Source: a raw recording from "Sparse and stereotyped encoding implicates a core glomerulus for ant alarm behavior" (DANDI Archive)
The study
The authors image odour-evoked calcium signals in the antennal lobe, the first smell centre of the brain, in living clonal raider ants (Ooceraea biroi). They ask how alarm pheromones are represented across its glomeruli and how alike this is between individuals. General odorants and paraffin oil were also given.

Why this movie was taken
It is one of many recordings, from the set imaging both lobes at once, and is a negative control: paraffin oil alone, given from 2.3 to 7.3 s. The ant is a worker, 91 days into adulthood, with GCaMP6s in olfactory sensory neurons (brighter when calcium rises). The two lobes lie one above the other; right is anterior. Left panel: fluorescence, dim planes brightened. Right panel: rise over the first two volumes, black 0% or less to white +150%; falls are not shown, and tissue movement or depth drift can cause speckle, patches or bright edges. Each frame is a two-photon maximum projection of 8 of 33 planes (35-140 µm deep, 15 µm apart), so depth is lost. Sideways shifts were cancelled; bleaching was not corrected. 40 frames, about 1.2 s apart, 0 to 47.18 s; 0.77 µm per pixel.

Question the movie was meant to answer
Does fluorescence change in either antennal lobe during or after paraffin oil, and if so where and when?

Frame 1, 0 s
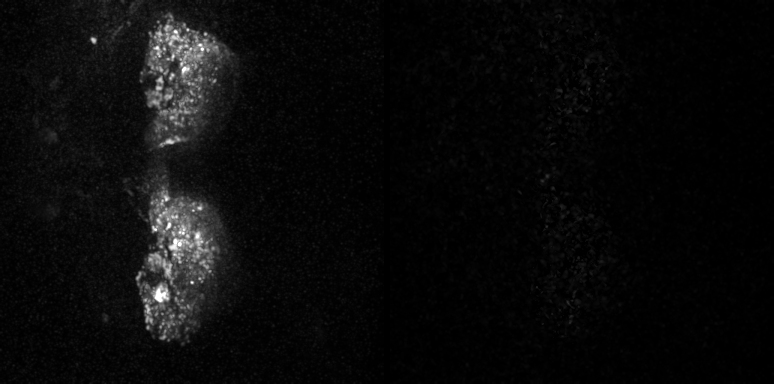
Both antennal lobes are at rest before the stimulus, and their olfactory sensory neuron axons glow with baseline GCaMP6s fluorescence. The cell bodies of these neurons sit in the antennae. Each axon runs down the antennal nerve and ends in a glomerulus, where it synapses onto projection neurons and local interneurons. In insects generally, neurons expressing the same receptor converge on the same glomerulus, so an odour becomes a pattern of active glomeruli; clonal raider ants have about 500. When odour opens the receptor channels, spikes invade the terminals, calcium enters and GCaMP6s brightens.

The axon terminals pack each lobe with fine bright grains, while the small dark gaps probably hold unlabelled tissue or tracts. One strongly bright spot in the posterior part of one lobe could reflect high resting calcium, dense expression or many overlapping terminals; brightness alone cannot separate these. The change map is nearly empty, with only faint speckle over the lobes, as expected because this volume is part of its own baseline.

From 2.3 s the ant receives paraffin oil, the odour solvent. The test is whether solvent vapour, airflow or valve switching alone drives any glomeruli, which would set the floor for judging pheromone responses.

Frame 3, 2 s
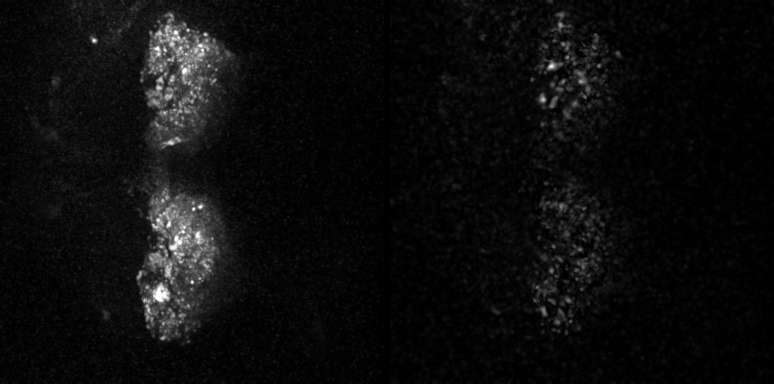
No clear odour response can be read yet. Both antennal lobes now show scattered small rises, and one lobe also has a few stronger, glomerulus-sized patches in its posterior half, beside the dark gaps. This volume falls almost exactly at paraffin onset (about 2.4 s), so sensory neurons have had little time to receive vapour, fire and load their terminals with calcium, and GCaMP6s itself needs a few hundred milliseconds to brighten.

Tissue movement is the likelier main cause: the dark gaps and terminal grains change shape in the fluorescence, and faint structures outside the lobes change too, as if the brain shifted in depth. The jump is also exaggerated because this is the first volume outside the baseline. A fast response to airflow or valve switching remains possible for the brightest patches. A true response should persist in the same glomeruli over the next volumes, perhaps with matching sites in the other lobe.

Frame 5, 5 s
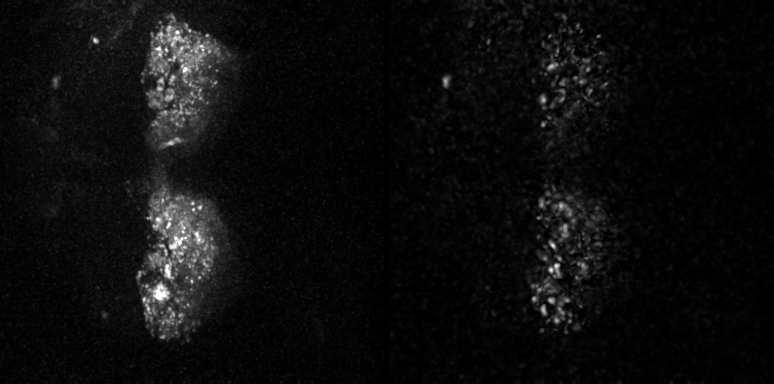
Sensory terminals in the lobe with the strongly bright spot now give a broader rise, at about the time an odour response could begin, but neither lobe yet shows a convincing one. In this ant's recordings with an alarm pheromone, responding glomeruli start to brighten only between about 4 and 6 s. Here, about 1.3 s into the stimulus, the onset patches had roughly halved in both lobes without disappearing. By 5 s many small patches brighten, mostly along the posterior half of the bright-spot lobe, while matching sites in the other lobe stay weaker.

A few of these foci were already faintly up at 4 s and have grown, so a slow calcium rise in some terminals is possible. But a separate spot well posterior to the lobes brightens at the same time, where these axons do not end. The terminal grains and dark gaps change shape again, and the two lobes appear about 1 µm closer together than at 4 s. A tilt or depth shift of the brain, perhaps from the ant's own movement, probably explains most of it. The next volumes must show whether the foci keep their sites and outlines as calcium signals should.

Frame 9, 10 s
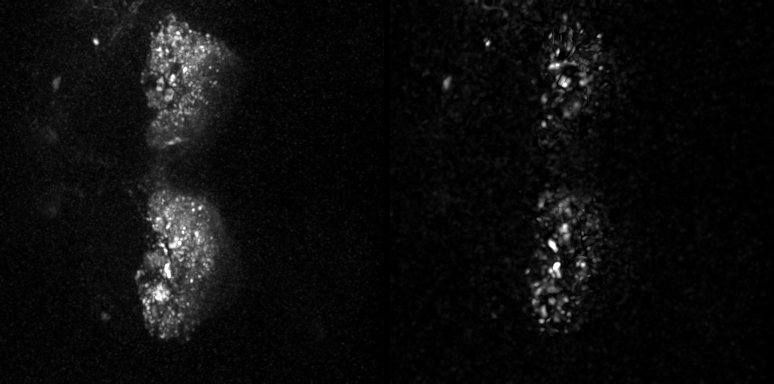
A few small foci in both antennal lobes now stay bright about 2 s after paraffin ended, but persistence alone cannot separate calcium from movement. In this ant's pheromone recordings, true responses peak around or after the end of the pulse and take many seconds to decay, so this timing would suit an odour response. The places suit it less: those responses lie mainly in the anterior half of each lobe, whereas most foci here sit further back. In the bright-spot lobe, two elongated foci beside the dark gaps were already rising at 5 s, strengthened by 7 s and remain bright, and a third on their midline side follows them. In the other lobe, a compact focus next to a dark gap emerged around 7 s and is brighter now.

The persistence weakens the idea of momentary jitter, and slow calcium in a few glomeruli is possible. A lasting depth shift probably explains much of it: the spot posterior to the lobes stays raised, a second, compact spot nearer the other lobe and nearby fibres brighten too, and the strongly bright spot loosens its shape and dims slightly. Decay of the foci while outside structures stay raised would favour calcium.

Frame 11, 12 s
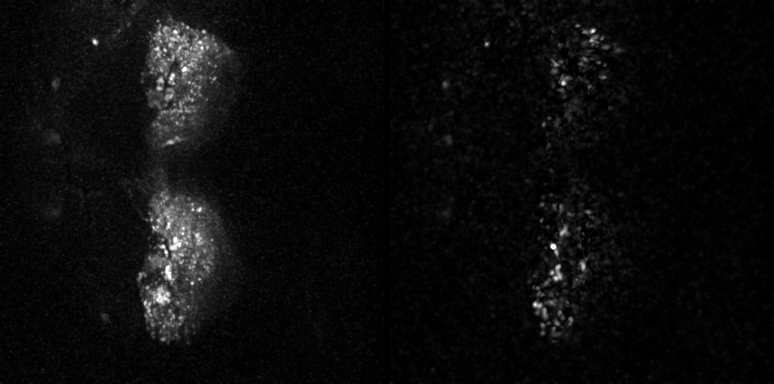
Both antennal lobes lose much of their apparent rise between 11 and 12 s, and the way they do so points to tissue movement more than to calcium. The rises were still widespread at 11 s, even slightly broader in the bright-spot lobe. They then fell sharply within one volume, together with the two raised spots outside the lobes and the nearby fibres. Calcium clearance in sensory terminals should not dim those outside structures in step, and this ant's pheromone responses decay over many seconds instead. The dark gaps reopen, another faint patch appears posterior to the lobes, and the lobes move apart by about 1.5 µm. The brain therefore probably moved partway back toward its starting depth, although the strongly bright spot stays dim and loose.

The test set at 10 s therefore came out against calcium for most of the signal. The compact focus in the other lobe shrinks to a small remnant, and new speckle appears along that lobe's edge farthest from the midline. The two foci in the bright-spot lobe persist, but weaker. Slow residual calcium there is possible, though incomplete return of the tissue is likelier.

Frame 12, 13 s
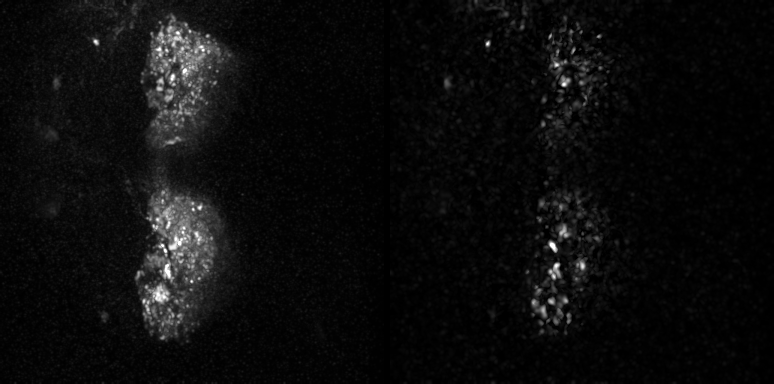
The same sites in both antennal lobes brighten again about 6 s after paraffin ended, so the fall at 12 s was a brief excursion rather than the end of the signal. The compact focus beside the dark gap in the other lobe regrows, and foci along the posterior half of the bright-spot lobe strengthen.

The two spots outside the lobes and the nearby fibres brighten with them, while the faint posterior patches seen at 12 s and the speckle along the other lobe's outer edge fade. Sensory terminals could fire a second time, but that would not explain this exchange of structures outside the lobes. The brain has probably slipped back toward the displaced depth it held at 10 to 11 s, perhaps as the ant moved.

A drop and recovery within about 2 s also fits poorly with slow GCaMP6s decay, weakening the case for residual calcium. A small calcium component beneath the movement cannot be excluded, but nothing here ties it to paraffin.

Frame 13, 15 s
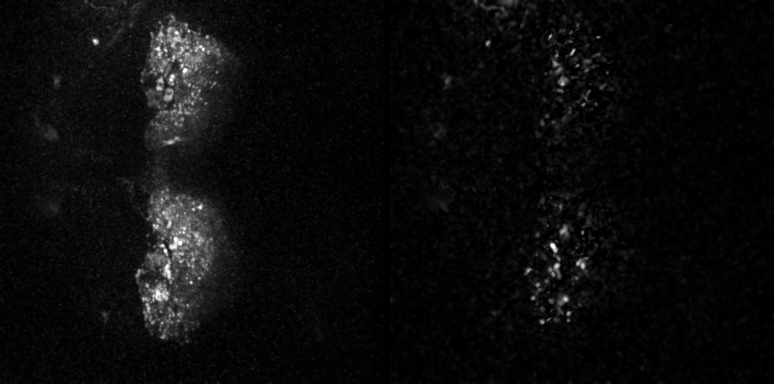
The brain appears to be moving again, and neither antennal lobe shows a new sensory response, about 7 s after paraffin ended. The features of the 12 s excursion partly return: faint patches posterior to the lobes reappear, speckle comes back along the other lobe's outer edge, and its dark gaps open as its compact focus dims. In the bright-spot lobe the cluster of rises farthest from the midline breaks into smaller points, and a new focus appears at the posterior edge.

This is not a simple return to that position, because a curved fibre outside the other lobe brightens while the compact spot posterior to that lobe dims. A tilt or a slightly different depth probably explains the mix better than two fixed positions.

The elongated focus beside the dark gap in the bright-spot lobe stays bright, losing about a fifth of its rise, while its neighbour loses about a third. They remain the best candidates for slow calcium in sensory terminals, but both fall together with the other rises, as they did at 12 s, so displaced tissue could equally explain them.

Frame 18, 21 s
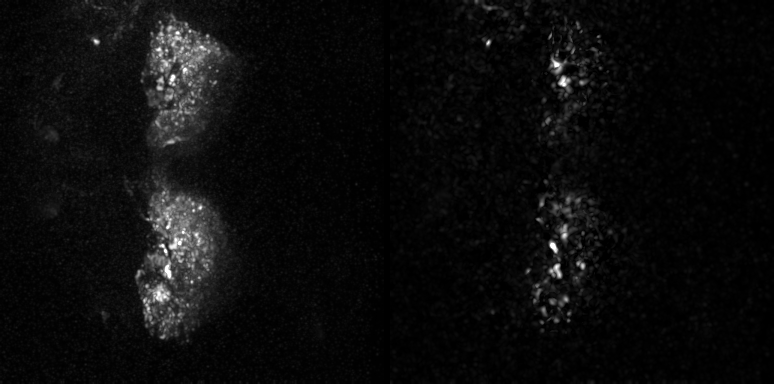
The antennal lobes separate into two behaviours, neither timed to paraffin, which ended almost 14 s ago. Between 15 and 16 s most small rises collapse in both lobes together, along with the faint posterior patches, as expected if the brain settled at a steadier depth. What survives is a pair of foci beside the dark gaps in each lobe. The elongated focus in the bright-spot lobe stays bright, while the other lobe's pair strengthens through 19 s.

The two pairs lie at roughly mirrored distances from the midline. Slow calcium in corresponding glomeruli is possible, but one focus has a hooked outline like a shifted edge, and small displacements beside dark gaps give large percentage rises.

By 21 s broader, weaker rises appear in the midline half of both lobes, more strongly in the bright-spot lobe. The compact spot just posterior to the other lobe, dim at 19 s, brightens with them, and the hooked focus forks, so another depth shift or tilt is probably the cause.

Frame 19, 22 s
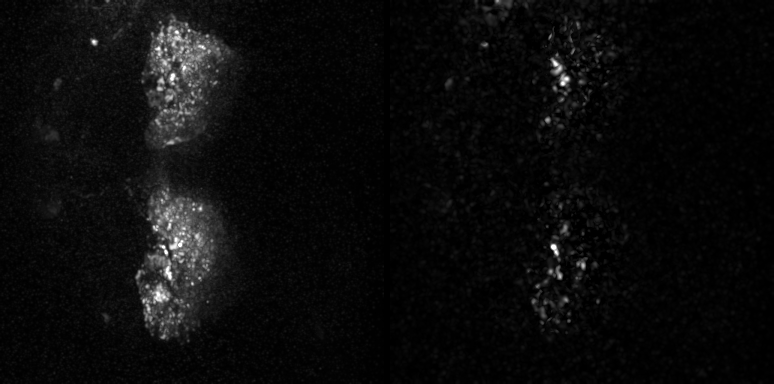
The broad rise in the midline half of the bright-spot lobe collapses within one volume, about 15 s after paraffin ended, so it was probably a brief tissue shift and not sensory firing. Strong GCaMP6s responses to pheromone in this same ant take roughly 8 to 20 s to halve. The compact spot posterior to the other lobe dims at the same time, while faint patches reappear further posterior, an exchange of outside structures like those at 12 and 15 s. Some small points in the midline half of the other lobe stay up, so the two lobes did not change equally, as a tilt would predict.

The elongated focus beside the dark gap survives again, slightly narrower and about 15% weaker, while its neighbour loses nearly half its rise. In the other lobe the pair stays bright, but the hooked focus loses the fork it showed at 21 s and returns to its outline of 19 s. A focus that changes shape without losing brightness suits terminals sliding through the imaged planes better than a glomerulus holding raised calcium, although slow calcium in the elongated focus remains possible.

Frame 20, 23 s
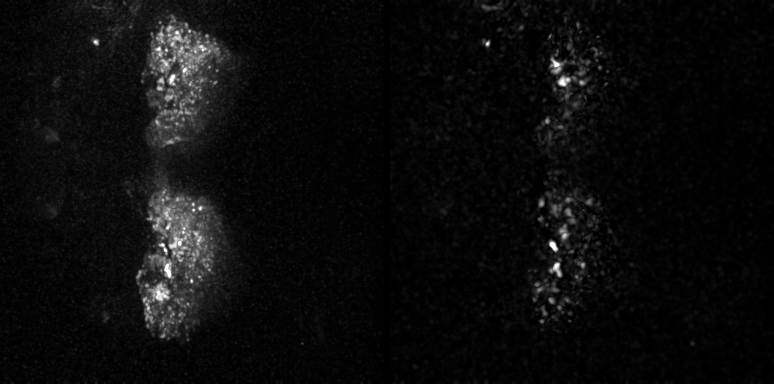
The broad rise in the midline half of the bright-spot lobe returns within one volume, about 16 s after paraffin ended, so the loss at 22 s was another brief excursion, like the one at 12 s. The compact spot posterior to the other lobe brightens again with it, while the fainter posterior patches fade and a curved fibre reappears outside that lobe. Sensory terminals cannot account for this exchange outside the lobes; the brain has probably slipped back toward its position at 21 s, perhaps because muscle contraction or haemolymph pumping moves the tissue repeatedly. The lobes also appear about 1 µm closer together again, nearly as at 21 s.

The pairs of foci beside the dark gaps follow the same cycle. The elongated focus recovers the small dip it made at 22 s, its neighbour nearly doubles, and the hooked focus in the other lobe forks again as at 21 s. Such quick recovery of outline and brightness further favours displaced terminals over calcium. The elongated focus is the steadiest, which leaves slow calcium open there, with nothing linking it to paraffin.

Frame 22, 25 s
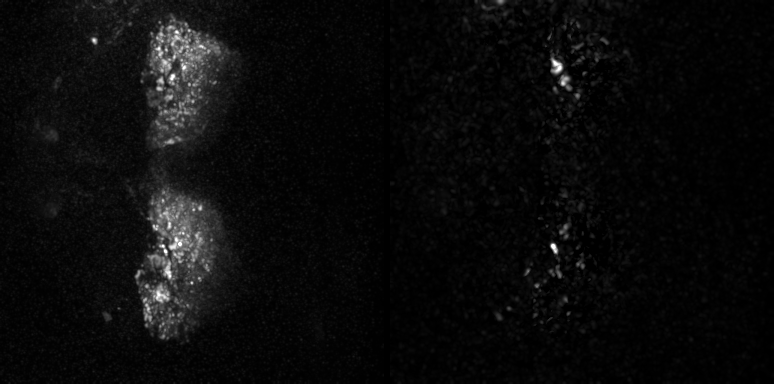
The antennal lobes pass through another displacement cycle, with no sign of a late paraffin response about 18 s after the stimulus ended. At 24 s the rises broaden in both lobes, extending along the midline half and posterior edge of the bright-spot lobe, then nearly all of them vanish by 25 s, while the lobes draw apart by about 1.3 µm. The compact spot posterior to the other lobe loses its rise in the same volume, while a faint patch posterior to the bright-spot lobe reappears, the kind of exchange seen in earlier excursions. Sensory terminals clearing calcium would not produce it. The collapses recur every few seconds. Intermittent body or muscle movement could do this, but so could a steady pump, because a fast rhythm sampled every 1.2 s can look irregular.

The elongated focus again stays bright, though weaker, while its neighbour drops sharply. In the other lobe, the hooked focus loses its anterior streak and becomes compact and slightly brighter, as its outline also tightened at 22 s. Slow calcium remains possible in these two survivors, but neither is tied to paraffin.

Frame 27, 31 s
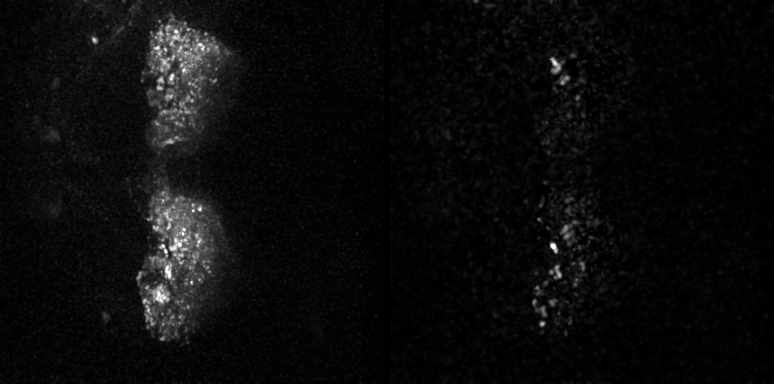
The brain keeps shifting, and neither antennal lobe shows a late paraffin response by 31 s, about 24 s after the stimulus ended. After a quiet volume at 27 s, weak rises spread through the bright-spot lobe by 29 s, especially far from the midline, drop at 30 s and return at 31 s. A faint patch posterior to that lobe appears only during the drop, again suggesting that tissue is exchanged between imaged depths. The compact spot posterior to the other lobe now brightens at 28 and 30 s, out of step with these rises, so the tilt probably differs from earlier cycles.

The elongated focus stays bright, although its outline narrows at 29 s, while the hooked focus persists but weakens by 31 s. Lasting displacement explains both without requiring calcium, though slow calcium in either cannot be excluded.

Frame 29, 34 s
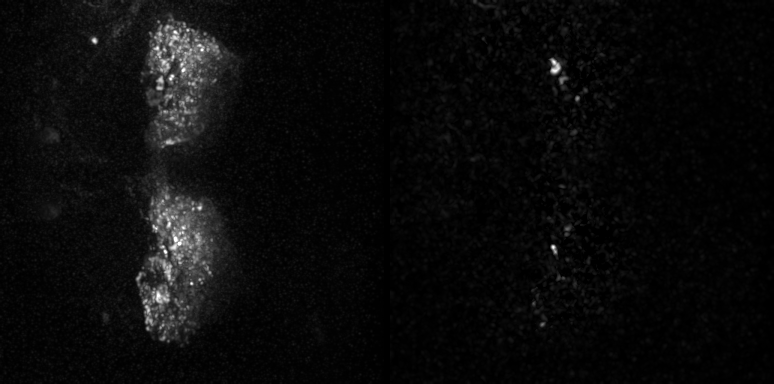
The brain probably shifts again about 26 s after paraffin ended, and neither antennal lobe shows a late sensory response. The weak rises in the bright-spot lobe persist through 33 s, then nearly all fade by 34 s, from the midline half to the cluster along its posterior edge. The large dark gap in that lobe looks wider in the same volume, as expected if different tissue entered the imaged planes.

The elongated focus, until now the steadiest candidate for slow calcium, narrows and dims along with its surroundings but does not disappear. Its partial fall within one volume suggests that much of its brightness depended on tissue position, although a smaller calcium component could remain. The hooked focus in the other lobe moves the opposite way, strengthening and regaining its curved outline. A tilt would explain these opposite changes; independent activity in the two glomerular regions is possible, but nothing links it to paraffin.

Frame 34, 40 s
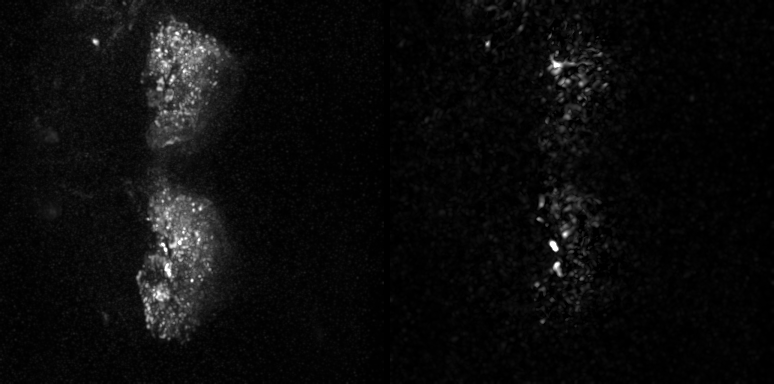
The brain probably makes its largest late displacement about 33 s after paraffin ended. Weak rises come and go in both antennal lobes at 36 to 38 s and are nearly gone at 39 s. By 40 s many small foci brighten together within one volume, mostly in the midline half of the bright-spot lobe and far from the midline in the other. Shared spontaneous firing of sensory neurons could do this, but the compact spot posterior to the other lobe and the fibres outside it brighten too, that lobe's dark gaps change shape, and the two lobes appear about 1.5 µm closer together than at 39 s.

The elongated focus clearly follows these cycles: it strengthens at 36 to 38 s, narrows at 39 s, then becomes brightest at 40 s as its neighbour returns. The hooked focus stretches into an anterior streak, as a shifted edge would. Slow calcium underneath remains possible, but a late paraffin response is unlikely.

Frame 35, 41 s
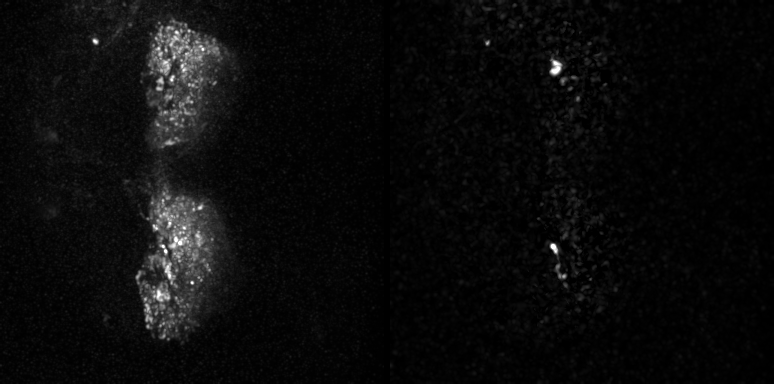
The brain probably slips partly back from the 40 s displacement, and the broad rises in both antennal lobes collapse within one volume, about 34 s after paraffin ended. The midline half of the bright-spot lobe and the small foci in the other lobe fade together, that lobe's dark gaps open again, and the two lobes move apart by about 0.7 µm. The curved fibre outside the other lobe fades with them, but the compact spot posterior to it dims only slightly, so outside structures support movement less clearly than before. The speed is the stronger argument: this ant's pheromone responses take roughly 8 to 20 s to halve, so shared spontaneous firing is an unlikely cause of a rise that comes and goes in about 2 s.

The elongated focus narrows, and its neighbour shrinks to a faint outline joined to it by a thin line, probably an edge of displaced tissue. The hooked focus instead loses its anterior streak and becomes compact and brighter. The two foci diverged the same way at 34 s, so the brain may be revisiting a similar tilt. Slow calcium in either is not excluded, but nothing links it to paraffin.

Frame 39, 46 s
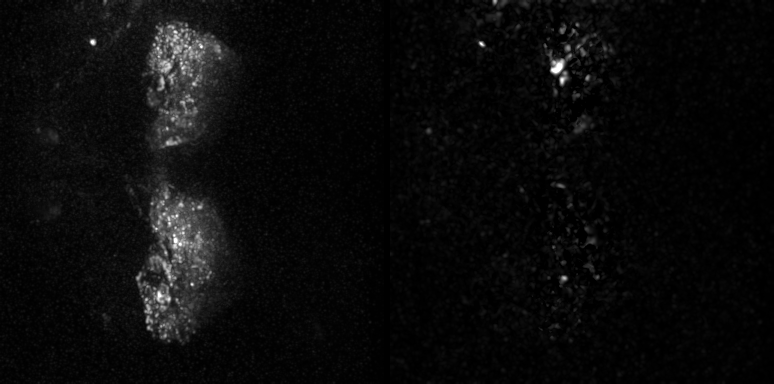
The brain probably shifts to a new position at 46 s, about 39 s after paraffin ended, with no convincing sensory response in either antennal lobe. The elongated focus, bright through 42 s, weakens at 44 to 45 s and is lost at 46 s. That decline over several seconds could reflect calcium clearance, but the edge of its dark gap changes shape and the bright grains there thin out, so displaced terminals explain it more simply. Its loss shows that the rise was not permanent.

The hooked focus in the other lobe stays bright and regains its partner at 45 s. Small foci then brighten far from that lobe's midline at 46 s, and a diffuse patch appears in its midline half. The patch could be one glomerulus active spontaneously. However, the spot posterior to that lobe brightens and moves slightly away from it, and another faint spot appears further posterior, favouring tilt or deformation of the tissue.

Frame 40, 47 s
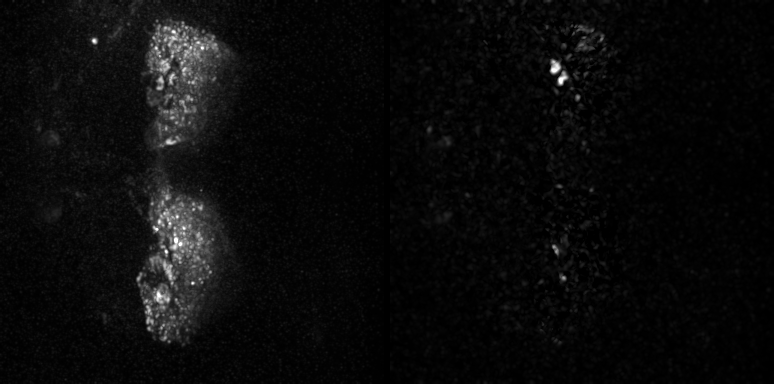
The brain probably slips again at 47 s, and the recording ends about 40 s after paraffin without a convincing sensory response in either antennal lobe. In the other lobe, the diffuse patch in the midline half vanishes within one volume, so a spontaneously active glomerulus now looks less likely, and the brighter small foci far from the midline fade to a weak cluster toward the anterior edge. The compact spot posterior to that lobe loses its rise, while faint patches further back, one behind each lobe, strengthen: an exchange of outside tissue like earlier excursions. The bright-spot lobe's dark gap also looks wider, and a weak rise returns beside it.

The hooked focus becomes more compact as its partner brightens. Both are the strongest remaining rises, and slow calcium there is possible, but neither is tied to the pulse and their outlines keep changing with position.

Overall, paraffin drove no clear, stimulus-locked response in this ant. The main sites that rise by about 90 to 340% with alarm pheromone in the same ant stayed mostly at or below 30% here, and the one that reached about 55% rose and fell with the displacement cycles. Movement could still hide a small response.

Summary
Olfactory sensory neurons in the antennae send axons into the antennal lobes, where calcium entering active terminals brightens GCaMP6s. At 0 s the terminals filled both lobes with resting fluorescence. Scattered rises appeared at about 2.4 s, around paraffin onset, and roughly halved by 4 s. Many small foci then brightened, mostly in the posterior half of the bright-spot lobe, and lasted to 11 s. They fell sharply at 12 s, partly returned at 13 s and largely fell again by 16 s. Similar cycles recurred until the end, with broad losses at 22, 25, 34 and 41 s and a large rise at 40 s. The lobes appeared 1 to 1.6 µm closer together during several of the broad rises, structures outside the lobes often changed in the same volumes and dark gaps changed shape, so the brain was probably moving in depth or tilting. Two foci beside dark gaps lasted longest: the elongated one, bright from 5 to 42 s with repeated dips, halved at 34 to 35 s and lost at 46 s, and the hooked one, which stayed bright from about 16 s, changed outline with the displacements and was strongest at 46 s.

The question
The movie answers this partly. Fluorescence changes in both lobes during and after paraffin, mainly in small foci beside dark gaps and along the posterior half of the bright-spot lobe. Timing alone does not rule out a response: in this ant's alarm-pheromone recordings, true responses begin at about 4 to 6 s and long outlast the pulse. Place and behaviour argue against one. Those responses lie mainly in the anterior half of each lobe, reach about 90 to 340% at the main sites and take roughly 8 to 20 s to halve; with paraffin the same sites mostly stay at or below 30%, and the one that reached about 55% followed the displacement cycles. The paraffin rises instead drop and recover within one or two volumes, and comparable changes at 40 to 41 s, over 30 s after paraffin, show that such rises do not need the stimulus. A strong, widespread response is therefore unlikely, but movement, a two-volume baseline and a single trial could hide a weak one.

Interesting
1. Long-lasting foci lie beside dark gaps in both lobes, at roughly mirrored distances from the midline. They could be corresponding glomeruli with slow spontaneous calcium, or matching tissue edges prone to displacement. The elongated and hooked sites stayed low in two pheromone recordings of this ant, while another ant given paraffin also showed a focus lasting from about 10 s to the end. I favour edges, with moderate confidence. A calcium-insensitive red marker imaged together with GCaMP6s would separate these.

2. The strongly bright spot at 0 s has no equally bright partner in the other lobe. It ends about 30% dimmer, against about 12 to 16% for the lobes, so uniform bleaching does not explain all of its loss. It could be a spontaneously active glomerulus, an expression difference or a depth effect; confidence is low. Repeat recordings in full depth, with antennal nerve transection, could test activity, and post-fixation anatomy could test expression.

3. The brain seems to shift repeatedly, perhaps through muscle contraction or haemolymph pumping. I am fairly confident of the movement but not of its source. Fast single-plane imaging alongside body video would show its rhythm.

